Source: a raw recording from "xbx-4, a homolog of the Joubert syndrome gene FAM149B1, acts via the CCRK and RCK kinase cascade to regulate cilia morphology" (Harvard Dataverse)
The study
The authors examine XBX-4, the worm homolog of the Joubert syndrome protein FAM149B1, in sensory cilia. The collection holds GFP time-lapses of AWA, amphid and phasmid cilia in wild type and dyf-18 mutants (DYF-18 is the worm CCRK kinase), made for kymographs and particle velocity measurements. All deposited recordings are included, also those filed as not moving or discarded; which group this one belongs to is not stated.

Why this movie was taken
It is one of several dyf-18(ok200) recordings of a live worm's head, imaged at the cilia of the AWA olfactory neuron. Grey is XBX-4::GFP, from a gpa-4-derived AWA promoter (inferred from the file name); dendrites and autofluorescence may also show. One panel, single plane, 224 frames 0.302 s apart (0 to 67.4 s), each the mean of 3 raw frames taken 100.7 ms apart; 512 x 512 px, 0.133 µm per pixel. No stimulus is recorded; age, immobilisation and orientation are unknown. Contrast is fixed with gamma 0.51, so bright spots may clip; there is no bleach correction. Black borders suggest motion alignment, so whole-image jumps or rotations may be artefacts.

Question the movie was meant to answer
How is XBX-4::GFP distributed in AWA cilia without normal DYF-18, and does any of it move along them; if so, in which direction and how fast?

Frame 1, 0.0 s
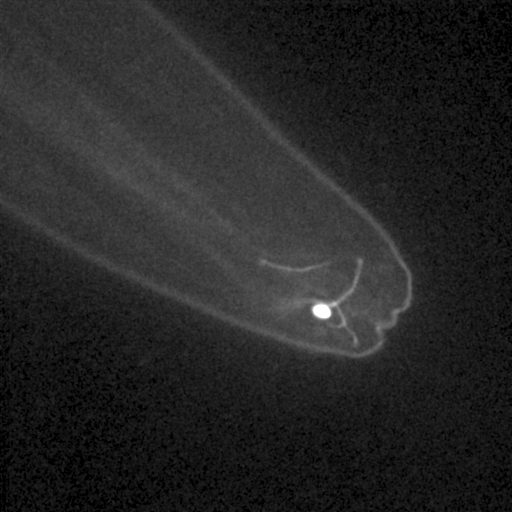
The pair of AWA neurons smell attractive odours such as diacetyl with cilia at their dendrite tips, in the worm's nose. In wild type, each AWA cilium branches into a tree-like arbor, with as many as 80 branches in electron microscopy (PMC3965213), spreading membrane for odorant receptors. Kinesin-2 motors carry intraflagellar transport trains toward the tips and dynein-2 brings them back; in other work, DYF-18 and the related kinase DYF-5 control AWA cilium length and branching. With dyf-18 mutant, this recording asks where XBX-4::GFP settles and whether any rides along the branches.

At the start, XBX-4 is very unevenly spread. Most sits in a saturated oval about 2.3 by 1.7 µm, just behind the branch point, probably the swollen dendritic ending or ciliary base; clipping enlarges its outline and hides its true concentration. From here one curved branch runs about 7 µm and another forks toward the nose tip, with a fine side loop returning from the fork toward the oval. Each holds far less XBX-4, with slight enrichment at some ends. A separate process about 9-10 µm long lies farther back, perhaps the partner AWA's cilium or a branch leaving the focal plane. The blurred streak behind the oval, probably dendrite, is about as bright as the branches, so XBX-4 drops steeply on both sides of the pool.

That could reflect blocked entry, excess retrieval or overexpression, but wild-type AWA endings in this collection are also brightest near the base, so it need not be a mutant effect. One frame cannot show transport.

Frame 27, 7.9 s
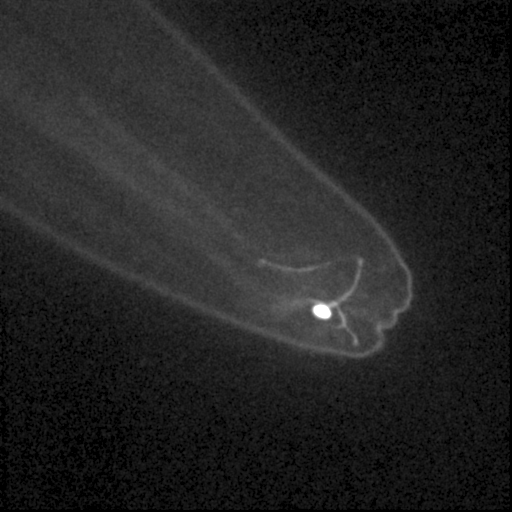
XBX-4 holds a nearly steady distribution over these 8 s: the basal pool stays saturated and in place, the branches keep their lengths and courses, and the modest enrichment at the ends of the curved and forked branches persists. No XBX-4 particle moves outward or back along the curved branch, the forked branch or the separate process, even when every frame of the interval is followed.

This does not rule out transport. IFT in other worm cilia runs at roughly 0.5-1.2 µm/s, so a train could cover much of the 7 µm curved branch in this time. But in wild-type AWA the IFT protein OSM-6 is seen moving in the primary stalk and only very rarely in thin branches (PMC11593760), so quiet branches are not in themselves abnormal. Diffusing protein, protein bound to membrane or axoneme, or trains carrying few XBX-4 molecules would also leave this steady profile.

A very faint trace bridges the separate process and the curved branch's end, and it was there from the start. The two may therefore be one long, recurving branch dipping out of focus, which makes the partner-AWA reading less certain.

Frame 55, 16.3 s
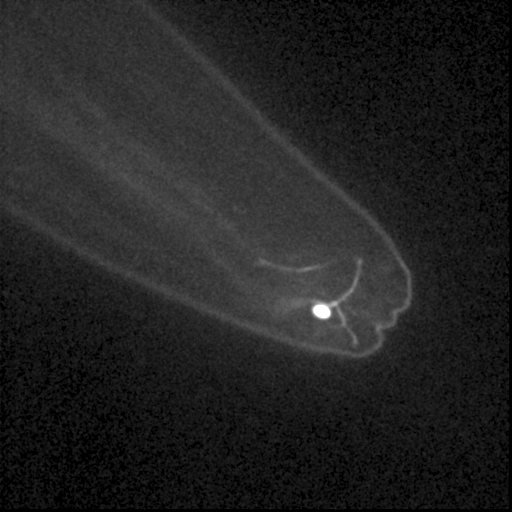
XBX-4 begins to shift in relative terms along the curved branch, although the AWA arbor itself neither grows nor retracts over 16 s. The outer half of this branch and its tip dim by roughly 15% after about 10 s, while the half nearest the basal pool, which had dipped slightly, brightens again. The pool stays saturated and in place, and no discrete XBX-4 particle can be followed along any branch.

The outer dimming could mean XBX-4 leaving the tip region, bleaching, or a slight tilt that lowers the outer branch in the focal plane. Bleaching alone would not brighten the inner half, so redistribution or tilt must contribute there. The side loop near the base is still present, only a little dimmer, so no branch has been lost.

A large basal reservoir beside sparsely filled branches would fit limited entry or efficient retrieval, but retention at the base would look the same. The faint bridge to the curved branch has not become clearer, so whether the separate process belongs to this arbor remains unresolved.

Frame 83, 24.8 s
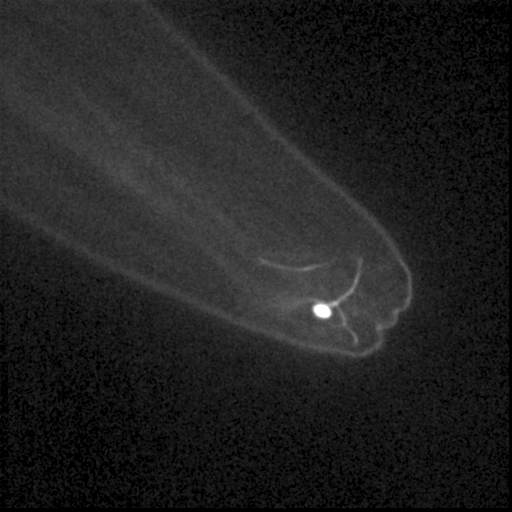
XBX-4 shows its first hint of directed movement: in the curved branch, a stretch about 15% brighter than its surroundings slides toward the base. It emerges in the outer half at about 17-18 s, lies 3.3 µm from the branch point at 20.5 s and has reached about 2.3 µm by 24.8 s, roughly 0.2-0.25 µm/s. As it appears, the whole outer part of the branch dims together.

This could be a patch of XBX-4 drawn back toward the base, but it is slower than the roughly 0.5-1.2 µm/s usual for worm IFT. The simultaneous outer dimming suggests another reading: a slow tilt could sweep the best-focused part of an inclined branch inward. The branch keeps nearly the same width as it dims, which gives the tilt no strong support, so neither reading is settled.

The forked branch and the separate process carry no such patch, and the arbor is not visibly remodelling. XBX-4 in those shafts is probably diffuse or bound along membrane or axoneme; photobleaching a segment would show whether molecules exchange.

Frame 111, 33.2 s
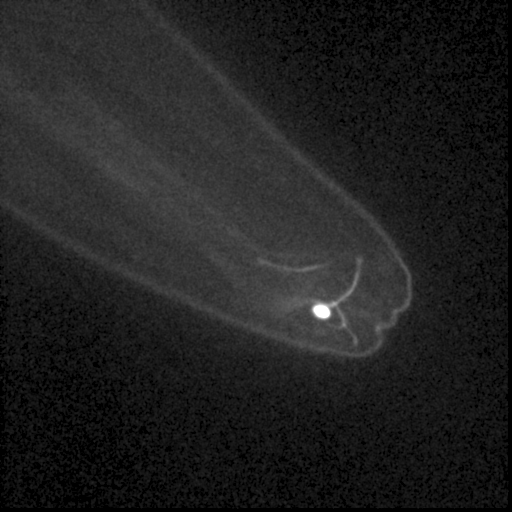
XBX-4's faint brighter stretch continues inward along the curved branch, reaching about 2 µm from the branch point at 26.6 s and little more than 1 µm near 30 s, where it merges with the bright junction. Nothing similar follows it, so this is one slow event lasting about 12 s, not a stream of returning trains. No outward movement can be followed.

The basal pool stays saturated, and the curved and forked branches keep their lengths and courses, so the mutant AWA arbor is stable over half a minute. The curved branch's tip spot and the side loop remain visible at close to their previous brightness, and the head outline has not moved measurably relative to the arbor. No sideways movement or roll is therefore evident, although movement along the optical axis could still change what is in focus.

A lasting tip spot could mean that XBX-4 is held at the end, or that trains pause there before turning around, or simply that the branch bends along the optical axis. The separate process keeps its length and its origin is unresolved.

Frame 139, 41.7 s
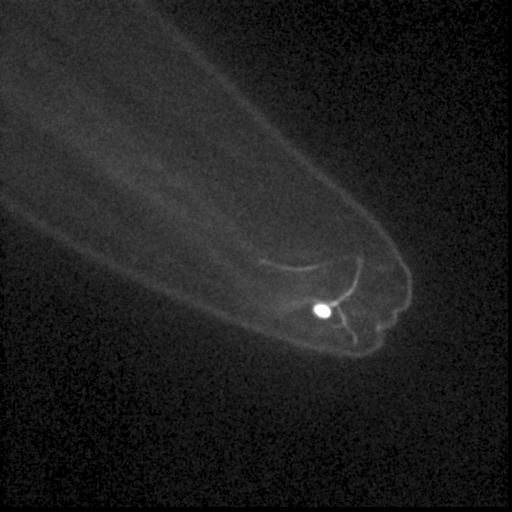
The mutant AWA arbor keeps its shape through 41.7 s: the curved and forked branches hold their lengths and courses, and XBX-4's basal pool is still saturated beside the branch point. No XBX-4 particle can be clearly followed along any branch in this interval. XBX-4 signal continues to sink slowly at the ends of the curved and forked branches while the inner part of the curved branch holds its level, so the curved branch is becoming more base-weighted. Autofluorescence of the head outline is falling too, so bleaching explains at least part of the dimming and it need not mean XBX-4 is being removed.

The few, long-lived branches would fit other work in which DYF-5 promotes AWA branching and restrains elongation, with DYF-18 acting upstream of it (PMC9391949). This recording cannot attribute the simple shape to the mutation without the arbor's full depth. Static branches also need not mean static contents: diffusion or sparse trains could still be exchanging XBX-4 unseen. The separate process still has no clear connection to the curved branch.

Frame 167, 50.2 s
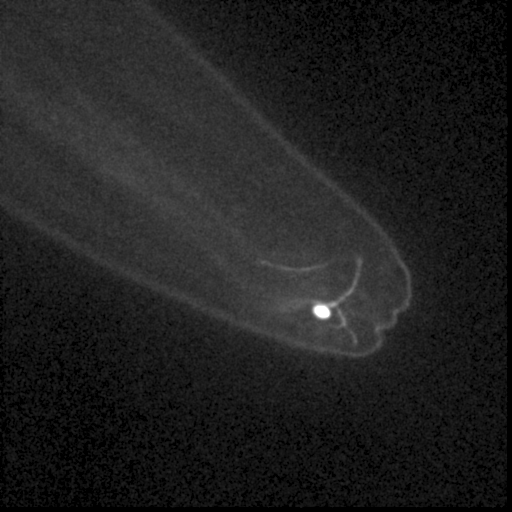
XBX-4 in the mutant AWA arbor continues its slow, unequal dimming through 50.2 s. The curved and forked branches hold their lengths, and no XBX-4 particle can be clearly followed outward or back. The fine side process midway along the fork is the loop seen from the start, still in place and not a new spur.

The basal pool's clipped outline has shrunk from about 2.3 by 1.7 µm at the start to 2.0 by 1.4 µm. The pool is therefore losing signal behind the saturation, at about the same time as the head's own autofluorescence fades, so bleaching is the likelier cause than XBX-4 draining into the branches. In the branches, a slowly sinking signal could also hide balanced entry and exit, or slow exchange of bound protein.

If DYF-18 loss disrupts the switch from outward to returning trains at the tips, one might expect XBX-4 to build up there. The end of the curved branch instead keeps fading with the shaft beside it, so no such build-up is visible over these seconds, although it could already have reached a steady state before recording began.

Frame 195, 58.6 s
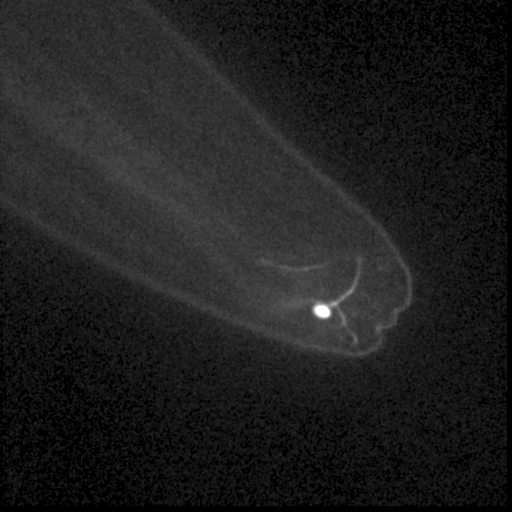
XBX-4 stays concentrated at the base of the mutant AWA ending through 58.6 s, with both main branches keeping their lengths and no XBX-4 particle that can be followed along them. The side loop and the separate process are dimmer but keep their courses, and the head outline shows no clear movement relative to the arbor. Autofluorescence has fallen as well, so bleaching accounts for much of this dimming. The inner part of the curved branch does not follow it: it holds its signal while the outer part keeps falling, so either XBX-4 is being replenished or retained nearest the pool, or this stretch has come into better focus.

The streak behind the basal pool, probably dendrite, has dimmed with the branches and remains about as bright as the curved shaft. If it lies in focus, XBX-4 is scarce on both sides of the pool, which would fit trapping at the ciliary base better than a backlog spreading into the dendrite. The display gamma lifts dim signal, so the true base-to-branch imbalance is even steeper than it looks. Trapping does not exclude slow exchange, and wild-type AWA endings in this collection are also brightest near the base, so it cannot be attributed to DYF-18 loss.

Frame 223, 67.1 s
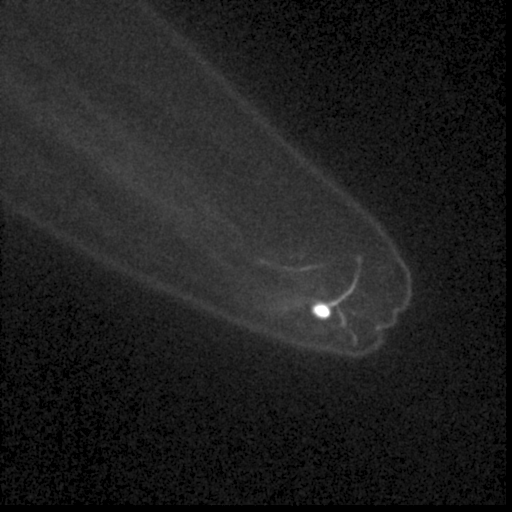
XBX-4 ends the recording more base-weighted along the curved branch than it began. The outer half of this branch has lost about half its signal since the start, as have the separate process and the autofluorescent head outline, while the inner 1-3 µm has lost almost none. Bleaching can explain the general loss. The spared stretch needs XBX-4 to be retained or supplied there, or a slow tilt that improves its focus. The basal pool is still saturated, with a smaller clipped outline of about 1.8 by 1.3 µm.

The forked branch now looks broken midway, but that stretch had been thinning for a minute and is down by about two thirds, close to the noise of a single frame. A true break or departing train is not shown. The side loop is faint but still there, and branch lengths have not changed.

In another dyf-18 worm of this collection, XBX-4 runs outward along a thin, looping branch at about 0.75 µm/s, in repeated trains. Trains that bright would have been recognised here, so this arbor lacked them, apart from the single faint inward-sliding stretch at about 17-30 s. Sparse or dim cargo and diffusion remain possible.

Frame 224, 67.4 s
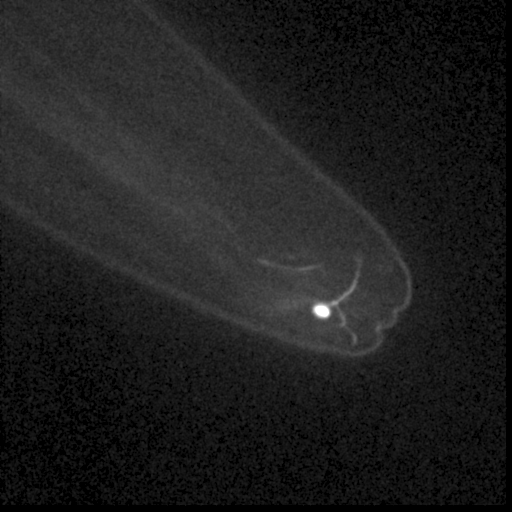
The mutant AWA arbor does not visibly change in the last 0.3 s: the basal pool, the curved branch and the lengths of both branches are as they were. XBX-4 in the middle of the forked branch looks more continuous than at 67.1 s, but it has been flickering by a similar amount from frame to frame over the preceding second because so little signal remains there. The difference therefore reports neither refilling nor a real gap; IFT at about 1 µm/s would in any case move protein only some 0.3 µm in this time.

The mutant arbor thus ends stable and base-heavy, with its branches thinned mostly by bleaching. No trains of XBX-4 have been resolved, and one faint, slow inward slide remains the only candidate for directed movement. Dim or sparse cargo would have escaped notice.

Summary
AWA olfactory neurons detect odours with branched cilia at their dendrite tips. Intraflagellar transport (IFT) supplies these cilia, and in other work DYF-18 helps control their length and branching. In this dyf-18 mutant, XBX-4 was already concentrated at 0 s in a saturated oval, clipped at about 2.3 by 1.7 µm, probably the ciliary base or swollen dendritic ending. Much less lay in one curved branch, one forked branch with a fine side loop, and a separate process farther back. That imbalance persisted to 67.4 s, and the main branches neither grew nor retracted measurably.

Signal fell slowly. The outer curved branch, the separate process and the autofluorescent head outline each lost about half, and the clipped pool outline shrank, which fits bleaching. The inner 1-3 µm of the curved branch lost almost nothing, so XBX-4 there was retained or supplied, or came into better focus. One faint brighter stretch, about 15% above its surroundings, slid toward the base along this branch from about 17 to 30 s. The side loop stayed in place, and the apparent gap in the forked branch at 67.1 s was no larger than single-frame noise.

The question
The movie answers this partly. Without normal DYF-18, XBX-4 is present in the AWA branches but strongly concentrated near the base, with modest enrichment at some branch ends that fades along with the shafts. Clipping prevents measuring the basal pool. Two wild-type recordings are also brightest near the base, so this concentration cannot be attributed to losing DYF-18, although the wild-type signal there is elongated and not a compact oval.

On movement, following all 224 frames along each branch shows no XBX-4 trains in either direction. The one candidate is the stretch sliding toward the base at about 0.2-0.25 µm/s, slower than the roughly 0.5-1.2 µm/s usual for worm IFT. It stands only modestly above the noise, and a slow tilt of an inclined branch could imitate it. In another dyf-18 worm of the collection, repeated XBX-4 trains run outward along a thin branch at about 0.75 µm/s. Losing DYF-18 therefore does not abolish XBX-4 movement, and trains that bright would have been recognised here. Dim or sparse trains and diffusion remain possible; in wild type, IFT is itself only very rarely seen in thin AWA branches (PMC11593760).

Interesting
1. Two dyf-18 arbors differ: XBX-4 runs in trains in one and not visibly in this one. The branches here may be of another kind, for example outgrowths of the periciliary membrane, which AWA forms when IFT is lost (PMC11593760), or the animal may have been less healthy. This is a guess. Imaging an IFT protein and a transition-zone marker together with XBX-4 would show which processes are true cilia.

2. XBX-4 falls steeply on both sides of the basal pool, and the blurred streak behind it is about as bright as the branches. It may be retained at the periciliary membrane or transition zone, or the dendrite may be out of focus. Endogenously tagged XBX-4 and photobleaching of the pool would test retention against overexpression.

3. The separate process, 9-10 µm long, shows no basal pool of its own, and a very faint trace links it to the curved branch's end. It could be one long branch curving back, as in the other dyf-18 worm, or the partner AWA's cilium. A z-stack with a membrane marker, or labelling one AWA only, would show its origin.

